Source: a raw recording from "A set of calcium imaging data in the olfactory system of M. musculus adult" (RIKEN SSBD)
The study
In vivo two-photon GCaMP imaging of the adult mouse olfactory system, from sensory neurons to mitral/tufted cells, comparing activity during nasal airflow (natural breathing, artificial sniffing or continuous flow) and during odors at several dilutions.

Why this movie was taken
It is one trial of a series with guaiacol or acetophenone under periodic or continuous airflow, not picked for what it shows. Here: guaiacol 1:1000 (from the file label) with periodic airflow, one artificial sniff per 0.6 s (inferred). The cells are mitral/tufted, probably dendrites in glomeruli (inferred); GCaMP variant not recorded. Both panels show the same 509 x 24 µm strip, 0.66 µm per pixel, enlarged 3x. Top: fluorescence in gray, fixed contrast, lightly smoothed. Bottom: dF/F against the mean of 47-52 s, 4 µm blur: black no change, red +30%, yellow +80%, white +150% or more, blue -25%, cyan -50%. There are 207 frames, 0.106 s apart, each the mean of 3 scans, covering 47.0-68.8 s of a 76 s recording. Stimulus times are not recorded; odor onset near 54 s is inferred from sampled trials of the series. No motion or bleaching correction; detector offset not subtracted.

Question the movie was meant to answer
Does fluorescence along the strip change with the sniffs or around the inferred odor time, and if so where, when and in which direction?

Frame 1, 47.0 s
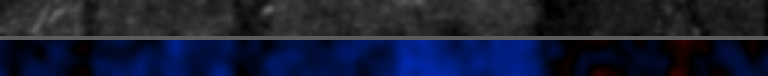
The strip probably crosses several olfactory bulb glomeruli, where mitral and tufted cells spread their apical dendritic tufts. Sensory neurons expressing one receptor type converge on each glomerulus and release glutamate onto these tufts, while periglomerular and other local interneurons restrain both partners. Depolarization lets calcium into the dendrites and GCaMP brightens, so the signal reports pooled tuft activity, smoothed by the sensor's slow decay. In other work, breathing-locked activity in the bulb is traced mainly to the pressure sensitivity of sensory neurons [PMC8007577], so glomeruli can follow sniffing without odor. This trial asks how guaiacol, arriving later, changes activity already paced by a sniff every 0.6 s.

No odor is expected yet. Textured neuropil fills broad domains separated by darker gaps, which may be the borders between glomeruli. Most domains sit below their own 47–52 s average. The deepest deficit, roughly 10–15%, fills a stretch about 95 µm long, a little over the median glomerulus diameter of about 78 µm in adult mice [PMC12686850], that ends sharply at a dark gap; tissue beyond the gap is near its average. Because that average pools several sniffs, the tufts are probably in a low phase between them, with this domain modulated most strongly. A slow drift in activity could look the same; one frame cannot separate them, nor show inhibition.

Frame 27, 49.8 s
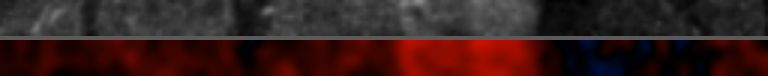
The tufts are being driven and released rhythmically before any odor is expected, which rules out slow drift as the reason for the first frame's deficit. In the strongly modulated domain, calcium peaks at 47.3, 48.0, 48.6, 49.1 and 49.8 s, with a trough after each of the first four, so it completes a cycle about every 0.6 s. The swing runs from roughly 20% below average to about 16% above it. Airflow pacing is the likely cause, although sniff times were not recorded: in companion trials of the same field under continuous airflow, this domain shows no such rhythm before odor.

The adjoining domain, about 90 µm long, rises as strongly at 47.4 and 48.0 s but reaches only 5–10% at the next three peaks, with a sharp step between the two. They are therefore probably separate glomeruli whose receptor inputs or local inhibition differ from cycle to cycle. Domains farther along that side follow weakly, by 5–10%, and tissue beyond the dark gap barely changes. Such selectivity argues against whole-field movement, though not against all local motion.

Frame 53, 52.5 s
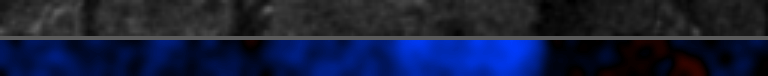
The tufts are still swinging with the airflow, and nothing yet suggests an odor response. The strong domain completes every cycle in this interval: calcium peaks about 13–18% above average at 50.4, 50.9, 51.6 and 52.2 s and falls to about 20% below at 50.1, 50.7, 51.2, 51.9 and 52.5 s. A period of just under 0.6 s accounts for nearly all of this variation, so a slower rhythm does not fit, and sniff-paced drive is well supported. The repeated trough probably reflects calcium clearance as receptor input lapses between sniffs; local inhibition could deepen it.

The adjoining domain keeps the same period but lags by about 0.05 s: at 52.1 s it is still slightly below average while the strong domain is above, and it peaks at 52.2–52.3 s. The domain beyond it peaks slightly earlier than either. Tissue beyond the dark gap still shows only weak changes.

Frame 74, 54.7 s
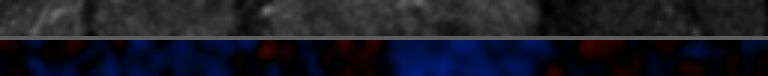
The tufts keep following the airflow, and odor recruitment remains unproven. At 53.9–54.0 s, near the inferred odor onset, calcium in the adjoining domain climbs to 20–25% above average, scarcely more than its earlier best of about 21%, while the strong domain reaches about 13%. The rise is gone by 54.2 s and lands where the 0.6 s cycle predicts a peak, and the next peak, at 54.6 s, is only about 9%. One strong airflow-driven sniff explains it without odor.

The neighbor's lag persists. At 53.2 and 54.4 s, in the rising phase, the strong domain leads; at 52.9 and 54.7 s it is already below average while the neighbor stays near or slightly above. The domain beyond that neighbor also rises at 54.4 s and peaks early. Such offsets may reflect differing receptor-input timing or local inhibition. The strong domain's swing is unchanged, with troughs still just over 20% below average at 53.0, 53.7 and 54.3 s, so its airflow drive is intact on the eve of the odor response.

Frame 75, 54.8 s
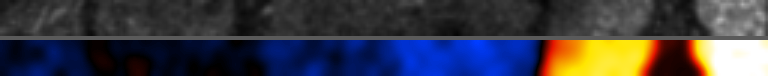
Guaiacol has very probably reached the receptors, and two glomeruli beyond the dark gap are recruited abruptly. Within one 0.106 s frame, calcium in the nearer domain's tufts goes from about average to roughly 80% above it; the farther one, cut off by the field's edge, reaches about 150% or more. A narrow strip between them rises only slightly, as expected of separate glomeruli. So steep and uniform a rise suggests a synchronous volley from sensory neurons whose receptors bind guaiacol, exciting the tufts directly and through local circuits.

These tufts barely followed airflow, whereas the strongly airflow-driven domain now falls to about 19% below average and its neighbor to about 9% below. Both depth and moment match the ordinary trough of the 0.6 s cycle, so inhibition by the recruited glomeruli is possible but not needed. Nor does the neighbor show any added drive yet, so its rise at 54.0 s looks like airflow rather than odor.

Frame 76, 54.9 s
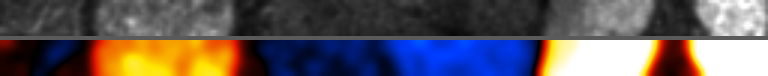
Guaiacol's recruitment is spreading to a third glomerulus while the first two are still being driven harder. The domain on the far side of the adjoining one, about 90 µm long, goes from near its average to roughly 60–80% above it in one frame, and the rise stops at the dark gaps on both sides. It had followed airflow only weakly. Its start about 0.1 s later could reflect receptors less sensitive to guaiacol, so that fewer sensory neurons fire early, or slower odor access or local inhibition.

Beyond the large gap, calcium in the nearer domain climbs from about 80% to 150% or more, and raw fluorescence in the farther one still increases. Between these recruited glomeruli, the strong domain stays about 20% below average and its neighbor 5–10% below. Both are at ordinary pre-odor trough levels when the cycle predicts a trough, so lateral inhibition remains untested; the next expected peak, near 55.1 s, is more telling.

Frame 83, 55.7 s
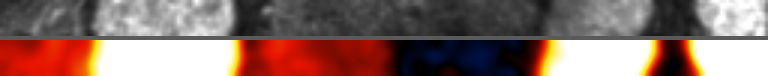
Guaiacol's drive comes in volleys at the sniff period, and the airflow-driven strong domain is already altered. The third glomerulus' tufts reach about 150% above average by 55.1 s, ease to roughly 90% at 55.4 s and surge again by 55.6 s. The nearer and farthest glomeruli dim and rebrighten on the same schedule. Sniffs could pace this, but so could pulsed odor delivery: in a companion guaiacol trial under continuous airflow, the volleys recur at the same 0.6 s. Calcium never falls back to average between volleys, because the next one arrives before it has cleared. Their shared second rise weakens the earlier inference that the third glomerulus consistently lags.

The strong domain, due to peak near 55.1 s, peaks late at 55.3 s and reaches only about 7% above average, against 13–18% before odor, then dips to about 13% below. Lateral inhibition is plausible, as is an added input arriving at another phase of the cycle. Its neighbor climbs to about 50%, more than twice its earlier maximum, suggesting added odor drive. The domain beyond the third glomerulus builds more gradually to about 25%.

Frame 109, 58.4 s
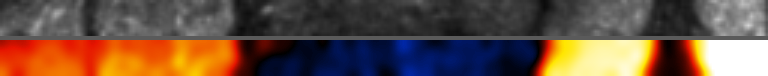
Guaiacol keeps driving the recruited glomeruli volley by volley. The third glomerulus' tufts fall from above 150% at 55.7 s to about 55% at 56.6 s, exceed 150% again at 57.5 and 58.0 s, then return to about 55% at 58.4 s; a volley arrives in every 0.6 s cycle between. Raw fluorescence at successive peaks declines by only about a tenth, so adaptation is slight.

The strong domain still cycles, but with a shrunken and delayed swing. Its peaks sink from about 5% above average at 55.8 s to 3% below at 58.2 s, while its troughs, 13–15% below, are shallower than before odor. It now peaks about 0.1 s later in the cycle than before, so at 57.5 and 58.0 s, when the recruited tufts are high, it sits 10–15% below average in phases where it formerly rose. Interneuron-mediated lateral inhibition fits, though strong inhibition of this kind is scarce in other work [PMC6367436]. A late guaiacol-driven input would also blunt and delay the swing: in the companion continuous-airflow trial, guaiacol excites this same domain late in the cycle.

Its neighbor still swings from about 20–25% above to 10% below, so most of its added drive is gone. The domain beyond the third glomerulus both builds and pulses, swinging by 10–20% around a level that reaches about 40%.

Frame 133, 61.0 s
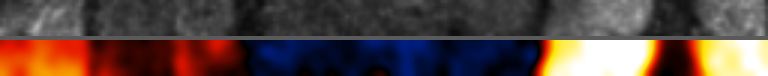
Guaiacol's volleys now stop in two of the recruited glomeruli. Calcium in the third glomerulus' tufts rises on every cycle through a last peak near 60.4 s, then drops from about 120% at 60.5 s to about 10% by 61.0 s, when the next volley was due. The farthest glomerulus dims too, but the nearer one jumps from about 65% back to nearly 150%. Odor washout could silence less sensitive receptors first; adaptation or local inhibition could also weaken the drive. The third glomerulus' final fall has the same pace as its falls between volleys, with calcium dropping about threefold in 0.3 s. Its calcium between volleys therefore needs no added input: each decline was simply cut short by the next volley.

The strong domain never rises above average: its delayed peaks sink from near average at 58.9 s to about 9% below at 60.7 s, with troughs of 12–17%. Its neighbor swings between about +10% and −15%, without lasting added drive. The domain beyond the third glomerulus climbs to about 50–55%, but each rise is followed by a dip to 30–40%, so it too is pulsed; its peaks come as the third glomerulus falls.

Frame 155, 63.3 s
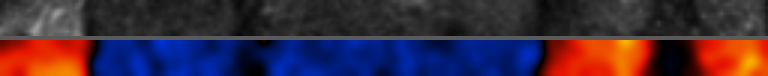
Guaiacol's drive is ending, each recruited glomerulus releases on its own time course, and the strong domain at once regains above-average peaks. The third glomerulus' tufts fall below average by 61.3 s and stay about 10% below. This undershoot could reflect post-excitatory inhibition or withdrawn sensory input.

The nearer glomerulus subsides over about 2 s, from nearly 150% to roughly 40%, in small steps, much more slowly than it fell between volleys. The farthest also declines, with a rebound to about 100% at 61.8 s. Lingering odor on more sensitive receptors could explain both. The domain beyond the third falls from about 45% to 30–35%; it outlasts its neighbor, so its signal is not spillover.

The strong domain peaks 11% above average at 61.2 s, then 10%, 7% and 5% on the next three sniffs, and its neighbor reaches about 16% at 62.3 s. Both return to ordinary troughs, 12–13% below average at 63.3 s. Release just as the recruited glomeruli fade fits relief from lateral inhibition, or removal of an odor input that had blunted the rhythm. Recovery is partial: the strong domain's swing is less than half its pre-odor size, and its peaks are already sinking.

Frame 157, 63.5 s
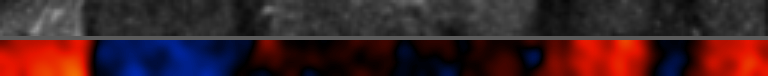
The airflow re-excites the strong domain and its neighbor while guaiacol's remaining excitation drains away. From 12–13% below average at 63.3 s, both sets of tufts climb through a partial rise at 63.4 s to just above average, by 2–3%, at 63.5 s. On the 0.6 s cycle, this runs from a trough to a peak. Both therefore still receive sniff-locked receptor drive, though the rise is smaller than before odor. The two climb together here, so the neighbor's pre-odor lag is not fixed.

The third glomerulus rises only from about 14% to 10% below average. Field-wide bleaching alone cannot explain that difference; lasting inhibition or reduced input remains possible. The nearer glomerulus slips from about 38% to 22% and the farthest from about 43% to 25% without a new volley, consistent with calcium clearance. The domain beyond the third stays near 30%.

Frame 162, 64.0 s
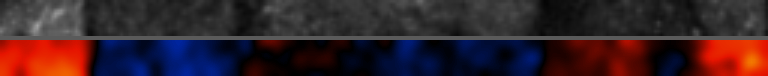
The strong domain and its neighbor complete another airflow cycle, but their drive has only partly recovered. Their tufts peak at 63.5–63.6 s, only 2–3% above average against about 15% before odor, then fall to 13–15% below. The neighbor reaches its trough first, at 63.8 s, and by 64.0 s is back at average while the strong domain, lowest at 63.9 s, is still about 5% below. The order has thus reversed from before odor. The neighbor's peaks still fall where its pre-odor cycle predicts, whereas the strong domain's come almost 0.1 s late, so the change lies in the strong domain, probably through slower receptor input or local inhibition.

The farthest glomerulus gives a rebound at 63.7–63.8 s: one spot in its tuft reaches 80–90%, the tuft as a whole about 50%, then both ease. It falls roughly half a cycle away from where guaiacol's volleys used to peak, so it does not simply continue them; a slow response to residual odor is plausible, as is activity in a few processes. The nearer glomerulus only declines, to about 10%, and the third stays about 10% below average with a shallow dip in step with the neighbor.

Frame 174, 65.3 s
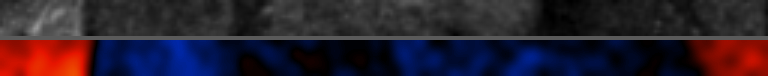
Guaiacol excitation has now drained from the nearer recruited glomerulus, while the farthest keeps a residual that waxes and wanes near the sniff period. The nearer tufts slide from about 10% above average to average by 64.9 s, then about 5% below, as expected of calcium clearance after receptor input ends. The farthest tufts are high (about 30–35%) at 64.5 and 64.9–65.1 s and low (about 17–22%) at 64.2, 64.7 and 65.3 s. These alternations roughly fit the 0.6 s cycle and involve most of its visible tuft, so the earlier rebound now looks less like activity in a single process. They remain about half a cycle away from guaiacol's former volleys.

The neighbor stays slightly ahead of the strong domain: it falls first at 64.2 s and is about 7% above average at 64.7 s while the strong domain is still 6% below. The strong domain's delay therefore lasts beyond one sniff. Its peaks only touch average, about +1% at 64.1 s and −2% at 64.8 s, with troughs of 14–17%, so its recovery remains incomplete. The third glomerulus stays about 10% below, rising and dipping by a few percent with the neighbor, and the domain beyond it sinks slowly from about 30% to 26%.

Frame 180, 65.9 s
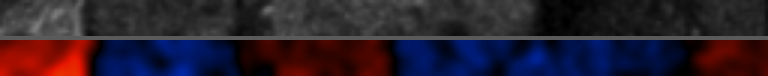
The airflow rhythm continues, but the strong domain's tufts now cycle wholly below their pre-odor average. Their calcium peaks at about 4% below average at 65.4 s, falls to 18% below by 65.7 s, and has recovered to 8% below by 65.9 s. Their release and re-excitation are intact, so reduced receptor drive or lingering inhibition probably shrinks the swing, while its whole level sinks slowly from sniff to sniff. Draining guaiacol-evoked calcium could lower the level; bleaching could add to this.

The neighbor still leads by up to one frame: it bottoms near 65.6 s and climbs to about 7% above average by 65.9 s, so its drive is recovering better.

The farthest glomerulus gives another small rise, to about 16% at 65.6–65.7 s, weaker than its last, then eases to about 8%. Its guaiacol-linked residual is probably draining away. The domain beyond the third slips from about 30% to 20%. The third glomerulus, about 10% below average, follows the neighbor by a few percent, and the nearer one stays slightly below average.

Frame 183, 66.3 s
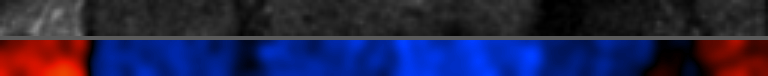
The airflow-driven tufts release again after another weakened sniff, while the farthest glomerulus rises in the opposite phase. The strong domain peaks about 7% below average at 66.0 s, then drops to about 21% below by 66.3 s. Successive cycles without an above-average peak make reduced receptor drive or lingering inhibition more likely than one poor sniff, though bleaching could still contribute.

The neighbor is already falling at 66.0 s, so it still leads slightly. It goes from about 7% above average to 15% below by 66.3 s, a somewhat larger swing.

The farthest glomerulus' tufts edge up from about 8% to 12–13%, near the time one cycle after their last small rise. The residual is therefore still weakly paced; its timing, opposite to that of the airflow-driven pair and about half a cycle from guaiacol's earlier volleys, argues against shared motion and may reflect a slower receptor input. The domain beyond the third glomerulus stays at 20–22%, so its decline is holding.

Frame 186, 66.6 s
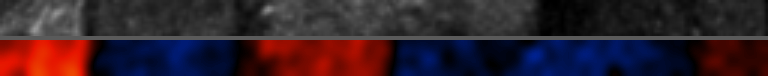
The next sniff re-excites the two airflow-driven glomeruli, and their recovery diverges further. Calcium in the neighbor's tufts climbs from about 15% below average to roughly average by 66.4 s, then to about 15% above at 66.5–66.6 s, where it levels off. This is its strongest peak in about 4 s and lies within its pre-odor range, so its receptor drive is probably approaching its former strength.

The strong domain is later: it is still about 19% below at 66.4 s and reaches only 4% below average by 66.6 s. With the neighbor well above its own average, field-wide bleaching poorly explains this difference; reduced receptor input or lingering local inhibition fits better.

The farthest glomerulus again moves oppositely, easing from about 12% to 6%. The domain beyond the third goes from about 19% to 27%, possibly weak pacing on a sustained level. The third glomerulus rises with the neighbor, from 14% to 6% below average, and the nearer one stays slightly below average.

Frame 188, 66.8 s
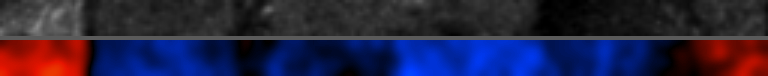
The two airflow-driven glomeruli release together as the sniff's drive lapses, and the strong domain has passed another cycle without rising above its pre-odor average. The neighbor's tufts fall from about 15% above average to 6% above at 66.7 s, then to about 7% below by 66.8 s. The strong domain eases from 4% to 9% below, then drops to about 19% below. Its intact fall from a lowered peak again fits weaker receptor drive or lingering inhibition.

The neighbor's fall of more than 20% in 0.2 s shows that calcium and the sensor can reset within a sniff. The nearer glomerulus' 2 s decline after guaiacol therefore probably needed some continuing input; it was also several times slower than that glomerulus' own falls between volleys.

The farthest glomerulus rises weakly and patchily, from about 6% to 15%, so its opposite timing to the airflow-driven pair persists.

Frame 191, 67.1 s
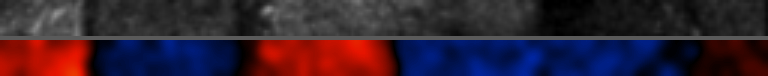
The next sniff drives the neighbor's tufts back to about full pre-odor strength, while the strong domain again responds late and weakly. Calcium in the neighbor goes from about 7% below average to just under average at 66.9 s, then jumps to roughly 19% above in one frame and holds at about 20% by 67.1 s. This peak beats the one a cycle earlier and matches the larger airflow peaks before odor. The steep, tuft-wide rise suggests that its sensory neurons again fire in a synchronous volley.

The strong domain is still about 22% below at 66.9 s and climbs only to 10% below average by 67.1 s, so it stays behind. Its true peak may not yet have come. Since the two meet at a sharp border, the lasting deficit is probably specific to this glomerulus: less receptor drive or lingering local inhibition.

The farthest glomerulus again eases, from about 15% to 5%, as the neighbor rises, so its opposite timing holds.

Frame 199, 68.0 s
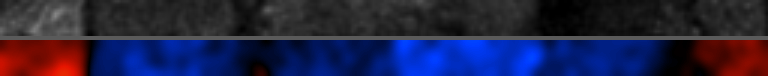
The two airflow-driven glomeruli complete another sniff cycle, and the neighbor's recovery proves uneven. Calcium in its tufts falls from about 20% above average through 13% at 67.2 s to 10% below by 67.4 s, climbs only to about 14% above at 67.7 s, then sinks to about 9% below by 68.0 s. Such cycle-to-cycle variation was present before odor too, so its receptor drive probably varies from sniff to sniff.

The strong domain eases up to 7% below average at 67.2 s while the neighbor already falls, drops to about 23% below and peaks again near −9% at 67.7 s, this time in the same frame as its neighbor. Its lowered swing persists, still fitting weaker input or lingering inhibition.

The farthest glomerulus rises only weakly, to about 6% at 67.5 s and 12% at 68.0 s, keeping its opposite timing. The third glomerulus dips slightly with the neighbor both times, as expected of weak airflow pacing. The domain beyond it slips from almost 30% to 17%.

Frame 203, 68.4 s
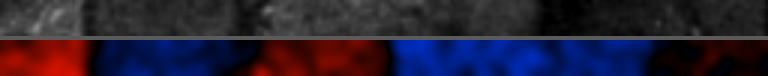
The next sniff re-excites the airflow-driven tufts, again far more effectively in the neighbor than in the strong domain. Both share a trough near 68.1 s. The neighbor then climbs from about 13% below average to 10% above over three frames and begins to level off, well short of its 20% peak at 67.1 s. The strong domain goes only from 26% below to about 14% below. Its persistent deficit beside a recovered neighbor still fits reduced receptor drive or lingering inhibition.

The third glomerulus rises in step, from about −15% to −7%, which strengthens the evidence for weak airflow pacing there. The domain beyond it stays near 15–18%. The farthest glomerulus runs the other way, declining from about 15% to 2% as the others rise, probably because its residual drive arrives at a different latency. The nearer glomerulus stays about 12% below average.

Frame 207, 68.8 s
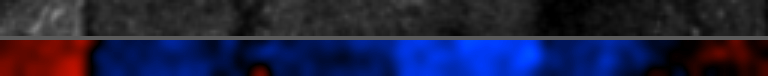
The airflow-driven tufts release together as another sniff's drive lapses. The neighbor's calcium drops at once from about 10% above average, so its last rise really was weak, and bottoms at 13% below by 68.7 s. The strong domain sinks from about −14% to −28%, its deepest trough. Both begin refilling by 68.8 s, with no clear lead for the neighbor this time, so that offset also varies. The strong domain's small swing persists to the end, fitting reduced receptor drive or lingering inhibition. Its level has sunk steadily since its brief rebound after the volleys stopped. Draining guaiacol-evoked calcium could explain this better than bleaching: in a companion guaiacol trial under continuous airflow, the same domain declines by about 20% over the same seconds, but in two acetophenone trials with sniffs it does not.

The third glomerulus follows shallowly, from −7% to about −12% and back. The domain beyond it slips from about 20% to 14%, so its sustained input is fading. The farthest glomerulus rises patchily from about zero to 5%, keeping its opposite phase.

Overall, sniffing paces some glomeruli before odor. Around the inferred odor time others are strongly excited in volleys, while the strong domain's swing is blunted, delayed and only partly restored.

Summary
Each glomerulus pools sensory neurons carrying one receptor type, which excite mitral/tufted tufts while local interneurons restrain them. GCaMP reports the resulting dendritic calcium. From 47 to 54.7 s, the strong domain and its neighbor rose and fell every 0.6 s, the strong domain from about −20% to +16%. At 54.8 s two glomeruli beyond the dark gap, which had barely followed airflow, brightened abruptly; the third followed at 54.9 s. Guaiacol is the probable cause. Volleys then recurred every 0.6 s, most exceeding 150%. The domain beyond the third built slowly, with pulses, to 50–55%. The third's volleys ended near 60.4 s and its calcium fell below average by 61.3 s, while the nearer glomerulus drained to average by 64.9 s and the farthest kept a small residual. During recruitment the strong domain's swing shrank to about a third, peaked about 0.1 s late and sank to a mean near −10%. As the volleys stopped it briefly peaked 11% above average, then its level slid until it swung between −14% and −28%. Its neighbor, boosted to 50% by the first volley, recovered unevenly, once reaching 20%.

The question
Yes, in both respects, although neither sniffs nor odor were timed. Every domain except the gaps carries some 0.6 s rhythm before odor, clearest in the strong domain, where it explains nearly all the variation; in companion trials under continuous airflow this rhythm is absent, so sniff pacing is well supported. Around the inferred odor time the direction depends on the glomerulus. Three rise steeply at 54.8–54.9 s and pulse until about 61 s, the neighbor rises briefly, and the domain beyond the third rises slowly. The strong domain is lowered and blunted while the others are driven. The localized excitation is convincing. Its attribution to guaiacol is inferred, but guaiacol recruits the nearer glomerulus in the companion continuous-airflow trial too, and acetophenone does not. The volleys may be paced by pulsed odor delivery as well as sniffs, because they recur at 0.6 s under continuous airflow. Percentages understate the true relative changes, because detector offset was not subtracted.

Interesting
1. The strongly airflow-driven glomerulus loses most of its swing during recruitment, regains above-average peaks the moment the volleys stop, then sinks again. Interglomerular inhibition could blunt it, although strong lateral inhibition is scarce in other work [PMC6367436]. Guaiacol silencing its receptors looks less likely, because guaiacol excites this domain under continuous airflow, late in the cycle; such an input could partly cancel the airflow rhythm and delay its peaks, but would not alone lower the mean. I am sure of the blunting and rebound, unsure of the cause. Imaging sensory terminals, then blocking local inhibition, would separate these.

2. The domain beyond the third glomerulus rises slowly, pulses by 10–20% as the third falls, and still holds about 15% at 68.8 s. It may integrate weak, late receptor input or lateral excitation. I am confident of the slow rise, which the continuous-airflow guaiacol trial repeats. Trials at several dilutions, with simultaneous terminal imaging, would test this.

3. The farthest glomerulus' late residual peaks roughly half a cycle away from both its own guaiacol volleys and the airflow-driven pair. Weak residual odor may reach threshold later in each sniff. I am only moderately sure, since the rises are small and patchy. Recording sniff times, imaging faster and shifting the sniff rate would test it.

